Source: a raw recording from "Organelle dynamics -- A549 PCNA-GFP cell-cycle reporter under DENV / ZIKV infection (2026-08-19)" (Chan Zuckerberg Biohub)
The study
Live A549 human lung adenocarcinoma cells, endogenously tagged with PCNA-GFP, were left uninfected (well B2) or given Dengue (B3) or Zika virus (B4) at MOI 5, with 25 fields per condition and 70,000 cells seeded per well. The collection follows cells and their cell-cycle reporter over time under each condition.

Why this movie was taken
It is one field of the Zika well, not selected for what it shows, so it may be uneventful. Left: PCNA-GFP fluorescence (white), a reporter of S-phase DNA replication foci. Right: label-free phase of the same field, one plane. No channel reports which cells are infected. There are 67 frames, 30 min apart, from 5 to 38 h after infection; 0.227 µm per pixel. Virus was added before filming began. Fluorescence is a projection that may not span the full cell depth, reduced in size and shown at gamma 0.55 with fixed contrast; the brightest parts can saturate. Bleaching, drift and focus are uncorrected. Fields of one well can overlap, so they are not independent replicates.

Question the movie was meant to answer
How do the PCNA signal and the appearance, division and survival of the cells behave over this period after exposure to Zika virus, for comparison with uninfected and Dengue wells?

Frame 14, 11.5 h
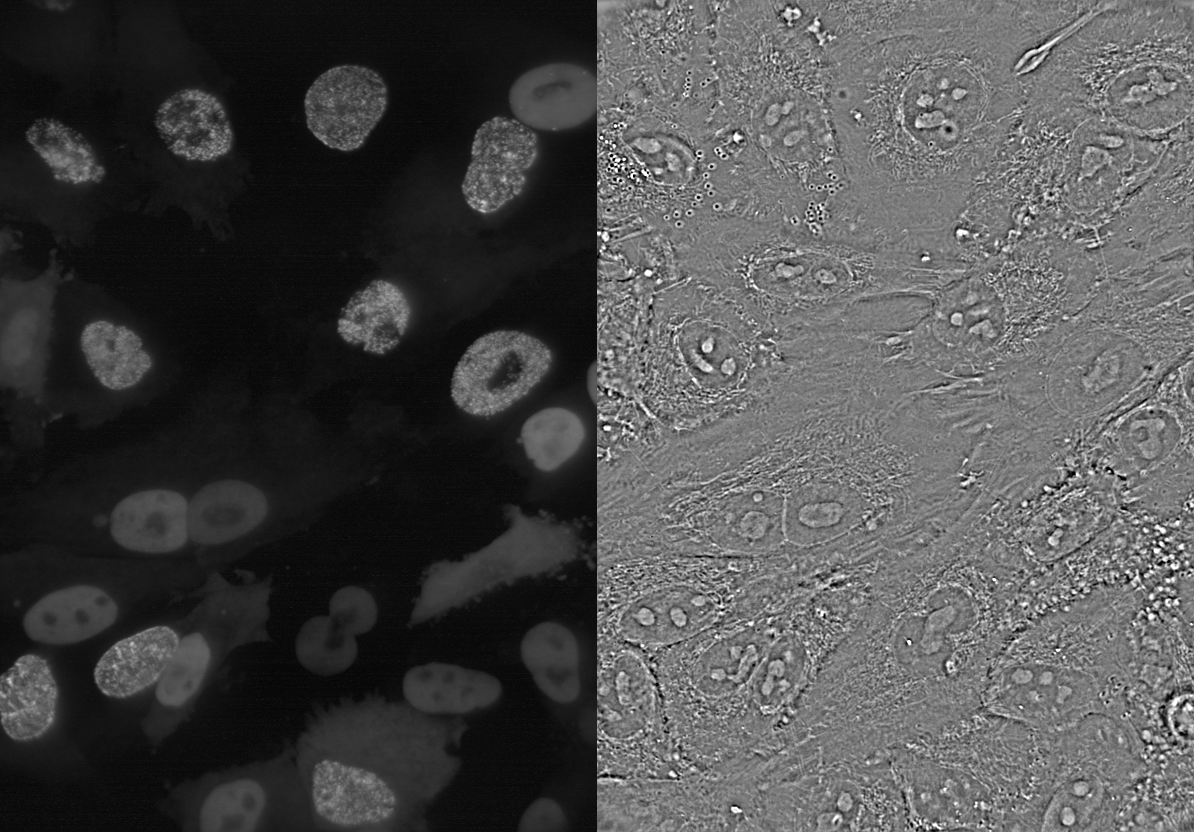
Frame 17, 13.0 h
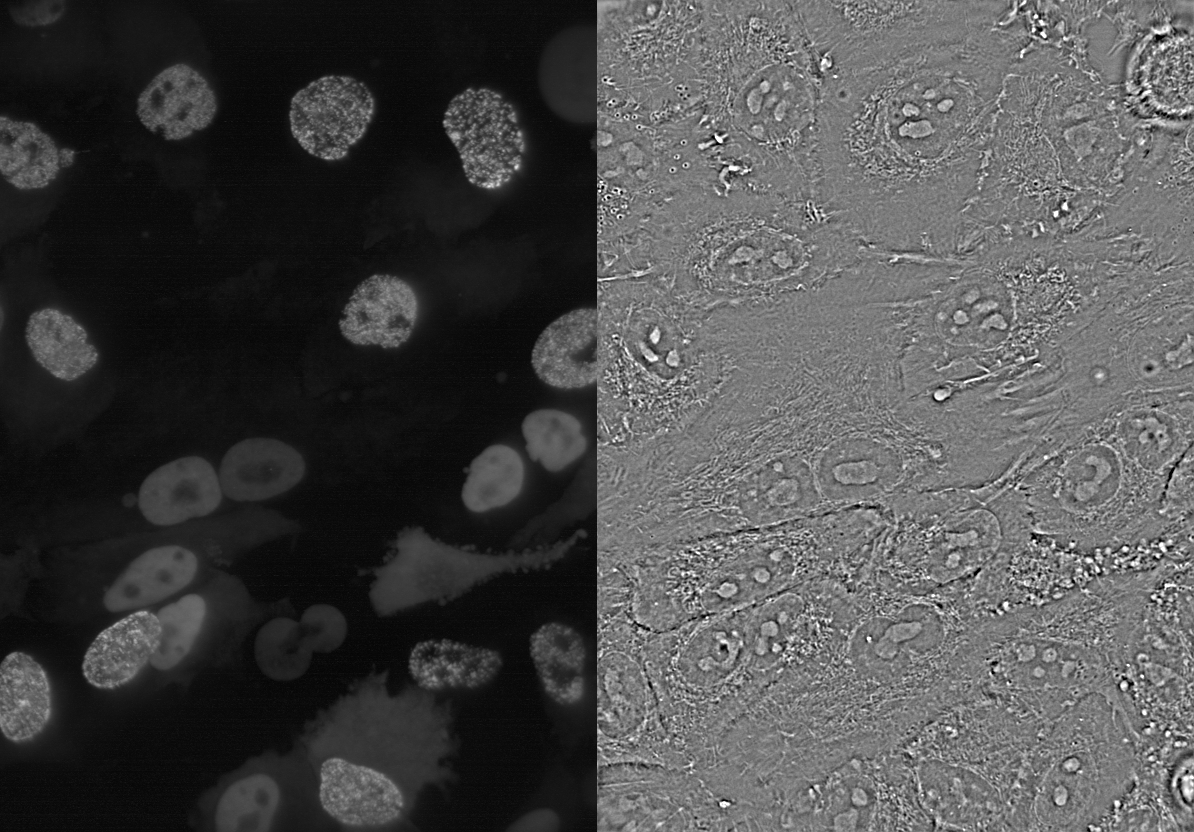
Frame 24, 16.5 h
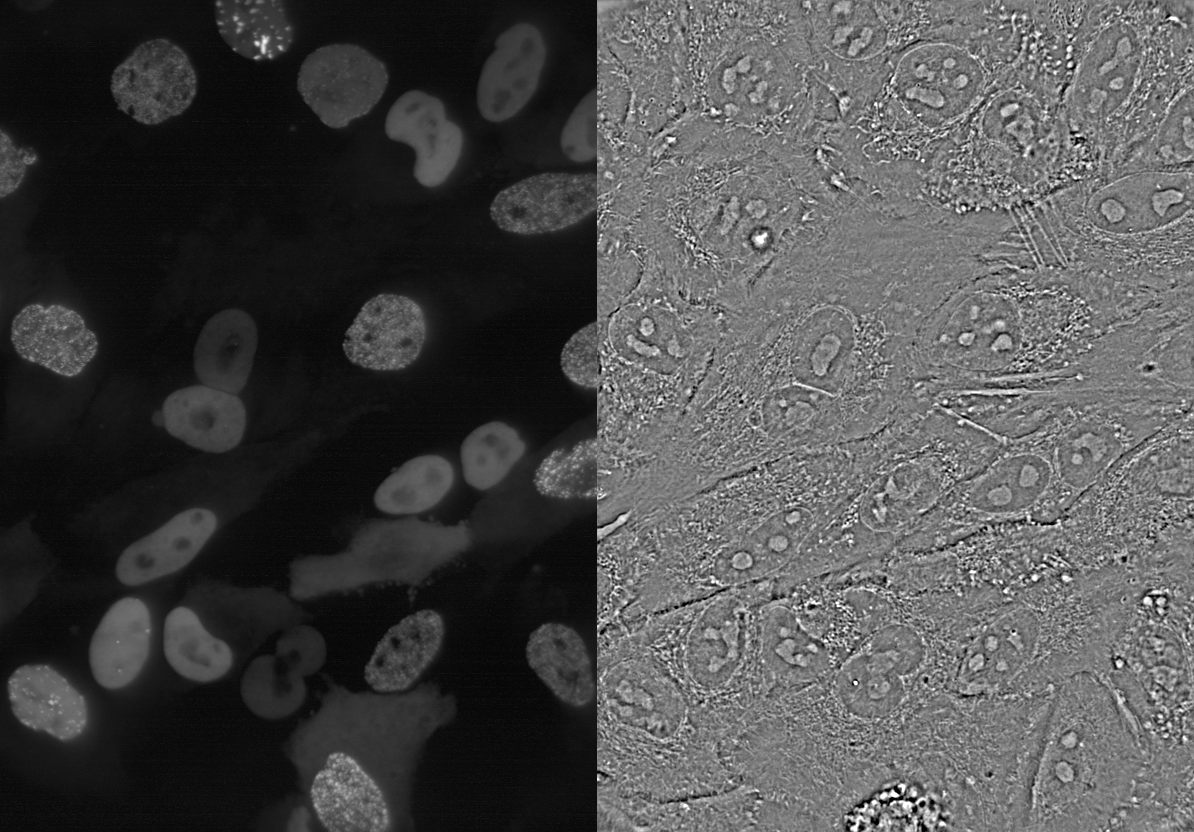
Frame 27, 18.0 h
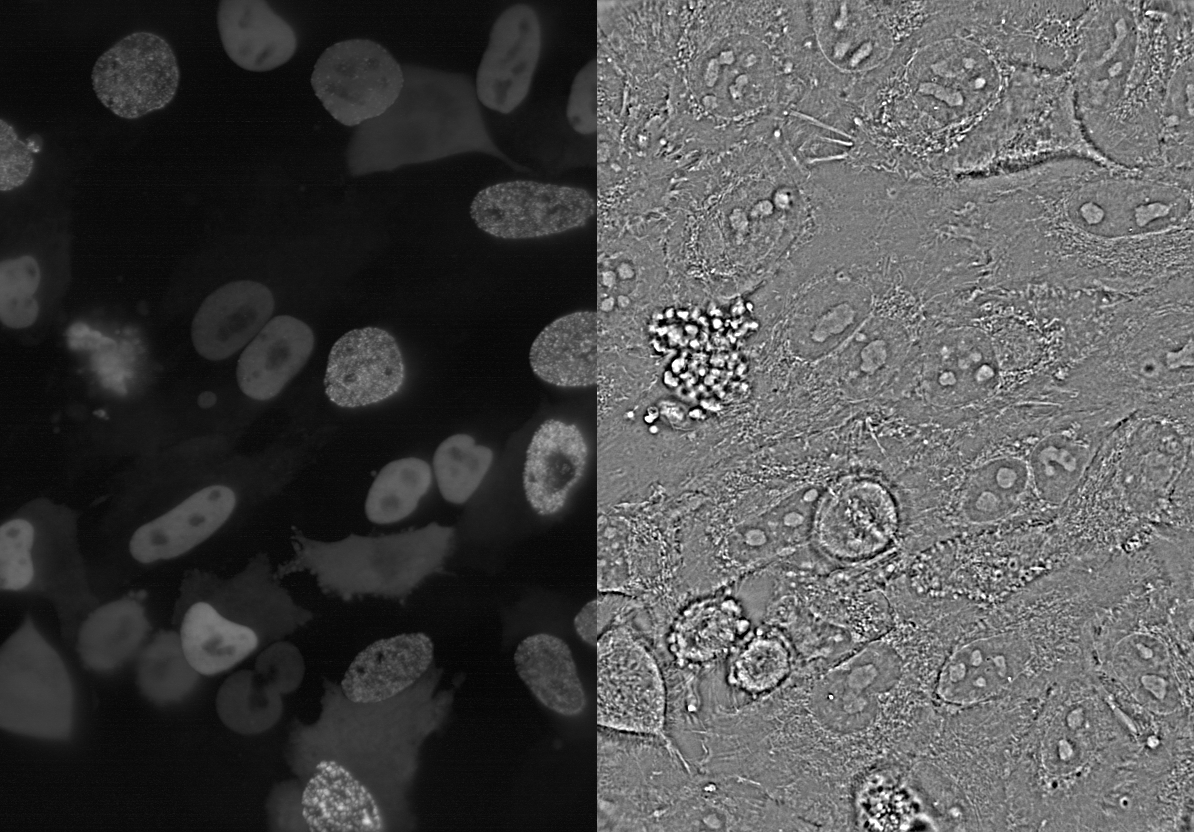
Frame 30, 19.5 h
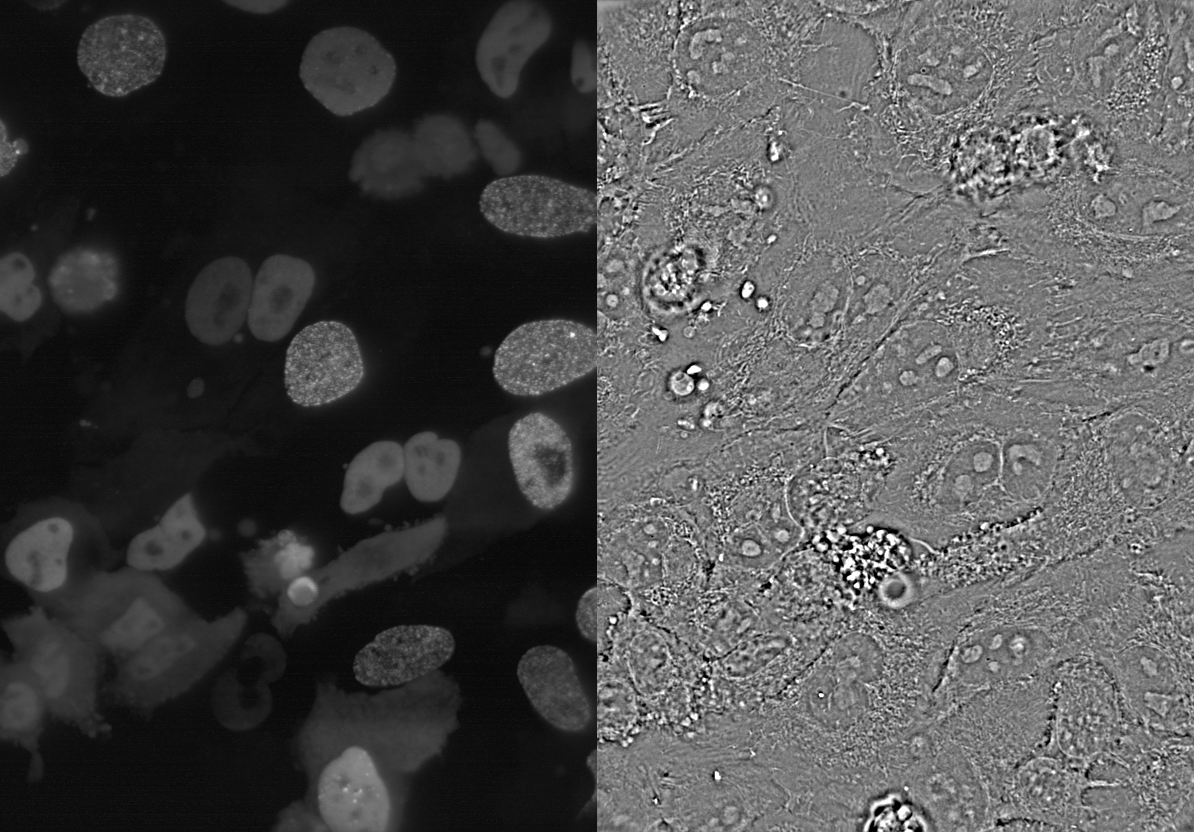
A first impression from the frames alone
Sister nuclei start S phase together, then one finishes on time while the other stays focal for many more hours. Seen: the upper-left sisters gain PCNA foci at 11-11.5 h. One can be followed with foci to about 29.5-30 h. The corner nucleus, probably its sister, clears its clusters by 23 h and its envelope opens at 25.5 h. The lower-right pair lies side by side at 5-9 h and gains foci at 12.5 and 13 h. One forms bright late clusters and clears by 26.5 h; the other keeps foci to about 32-33 h, never shows the bright-cluster stage and collapses by 38 h. Established: sisters usually have correlated cycle timing, and S here took about 14 h in several nuclei. Inference: something acquired by one cell after birth, such as infection, interferon signalling or replication stress, slowed one sister only. A sister is an internal control for clone, age and reporter level, so this is stronger than comparing unrelated cells. Links through the frame edge and the lower-right sisterhood are probable, not proven.

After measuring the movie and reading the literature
One neighbour finishes DNA copying, the other stalls
In this Zika-well field one of two adjacent, possibly sister, cells finishes copying its DNA and divides while the other shows copying sites for about 21 hours and never divides, but the film's other claimed pair was misidentified: its true sisters both failed to divide and died within about an hour of each other.

What the claim needs is missing: no infection marker, one well per condition, and too few filmed sister pairs scored for S outcome (exposed: 1 split of 2; uninfected: 0 of 1). The cause is therefore untested.

During S phase PCNA gathers into fine foci, then large bright clusters, then spreads evenly. The first reader proposed that in two sister pairs one cell finished this sequence while the other stayed focal. One of the two survives, without proof of sisterhood.

The first pair is misidentified. The mitotic cell at 5 h gives two daughters that gain foci at 11-11.5 h. The left one carries a bud or micronucleus and remains at the left edge until about 30.5 h. The corner nucleus that clusters and divides is another cell, present at the top while both daughters are in view. The true sisters differ in pattern: foci in the budded cell fade over 20-22 h, its sister keeps them to about 30 h. Neither divides in view and both appear to collapse at about 31-31.5 h.

The second pair holds in timing. Foci appear at 12.5 and 13 h. One nucleus reaches bright clusters, clears at 26.5 h and divides at about 29.5 h. The other keeps weak foci to about 33-34 h, without a bright stage, and is gone at 38 h. Late dimming of the field blurs its end time, not the preceding 6 h of difference.

A Dengue field gives a split in sisters whose division was filmed. They enter S about 1-2 h apart. One clusters and clears at 33.5 h. The other abruptly loses foci at 29 h and regains them from 33.5 h. Movement out of the projected depth could contribute to that loss, and it may have been about to finish. In another Zika field an adjacent pair stays focal together for close to 30 h.

Against a simple viral delay: uninfected S lasted up to 21.5 h in some nuclei, two nuclei in one uninfected cell cleared at different times, and one uninfected division was followed by S entries about 4 h apart. Zika-field nuclei that finished took about 10.5-13.5 h, no longer than uninfected ones (uncurated). One uninfected filmed pair finished within about 1 h and a clone cleared within about 5 h.

The best reading is a cell-by-cell failure to complete S, seen in four hand-picked pairs from exposed fields: two split, two failed together. The record reports no results. The nearest paper opened, PMC9093132, reports Zika DNA damage without obvious checkpoint activation. Scoring all filmed divisions in 25 fields per well, with end-point viral staining, would decide.

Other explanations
1. Pair 2 are neighbours, not sisters: not excluded, about 0.35. It removes the internal control in this movie.
2. Ordinary variation in S length: uninfected S was 14-16 h in the B2_0036 clone but 14.5-21.5 h in B2_0098, with one nucleus still clearing at 19 h. In B2_0098, two nuclei sharing one cytoplasm also differed: one had cleared while the other was focal at frame 53, both clear by frame 60. So 21 h, or a gap of a few hours, is not abnormal in itself; the missing bright stage and division is the stronger difference. About 0.3 for pair 2.
3. Inherited or mitotic defect: the budded daughter in pair 1 and a bud-like body beside one stalled B4_0099 nucleus fit damage from the mother; the B4_0099 pair may also be one binucleate cell. About 0.25; does not obviously explain pair 2.
4. Light damage or general toxicity: uninfected fields had the same imaging and most S phases there finished, so light alone is unlikely; it could add to virus stress.
5. Imaging: the projection may not span the nucleus, so a nucleus moving in depth could lose foci. Unlikely to explain pair 2, whose foci stay visible for 6 h after the neighbour clears and fade gradually. Not excluded for the Dengue nucleus, whose foci vanish in about one frame while it touches its sister, nor for the edge-cut pair 1 daughter.

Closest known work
Only one paper was opened. PMC9093132 (matched passages): Zika-infected human neural progenitors show DNA damage and unscheduled mitotic entry, with no obvious ATM activation and ATR no different from mock. Same: Zika and genome damage. Differs: progenitors, population assays in the passages read; no PCNA tracking or sister comparison there. Its lack of checkpoint activation does not support a replication-checkpoint cause.
PMC9937006 (opening only): a coronavirus arrests host cells in S phase through DNA polymerase delta. Another virus.
PMC5682681 (opening only): Zika MR766 raises gamma-H2AX in neural stem cells.
PMC5464964 (opening only): endogenous PCNA as a live cell-cycle reporter; same method, sister differences not checked.
Left as new: two S-phase splits (one in sisters whose division was filmed, in Dengue), described at single-cell level. Five short searches do not establish that this is unpublished.

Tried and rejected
The corner nucleus as sister of the upper-left cell: rejected, the true sister is at the left edge at the same time. CV peak as an automatic test for completion: rejected, peaks overlap. Automatic S-duration lists: many tracks break or merge, durations as short as 1.5-6 h are tracking errors, and the printed list was cut off before the end of the Dengue movie; no statistics were drawn. Identity loss of the slow lower-right nucleus: checked, not found. The first segmentation run printed nothing and one plotting call failed; both were redone. Not done: the other 3 listed movies, counts of stalled nuclei per well, phase signs of infection, an unbiased sample of sister pairs.

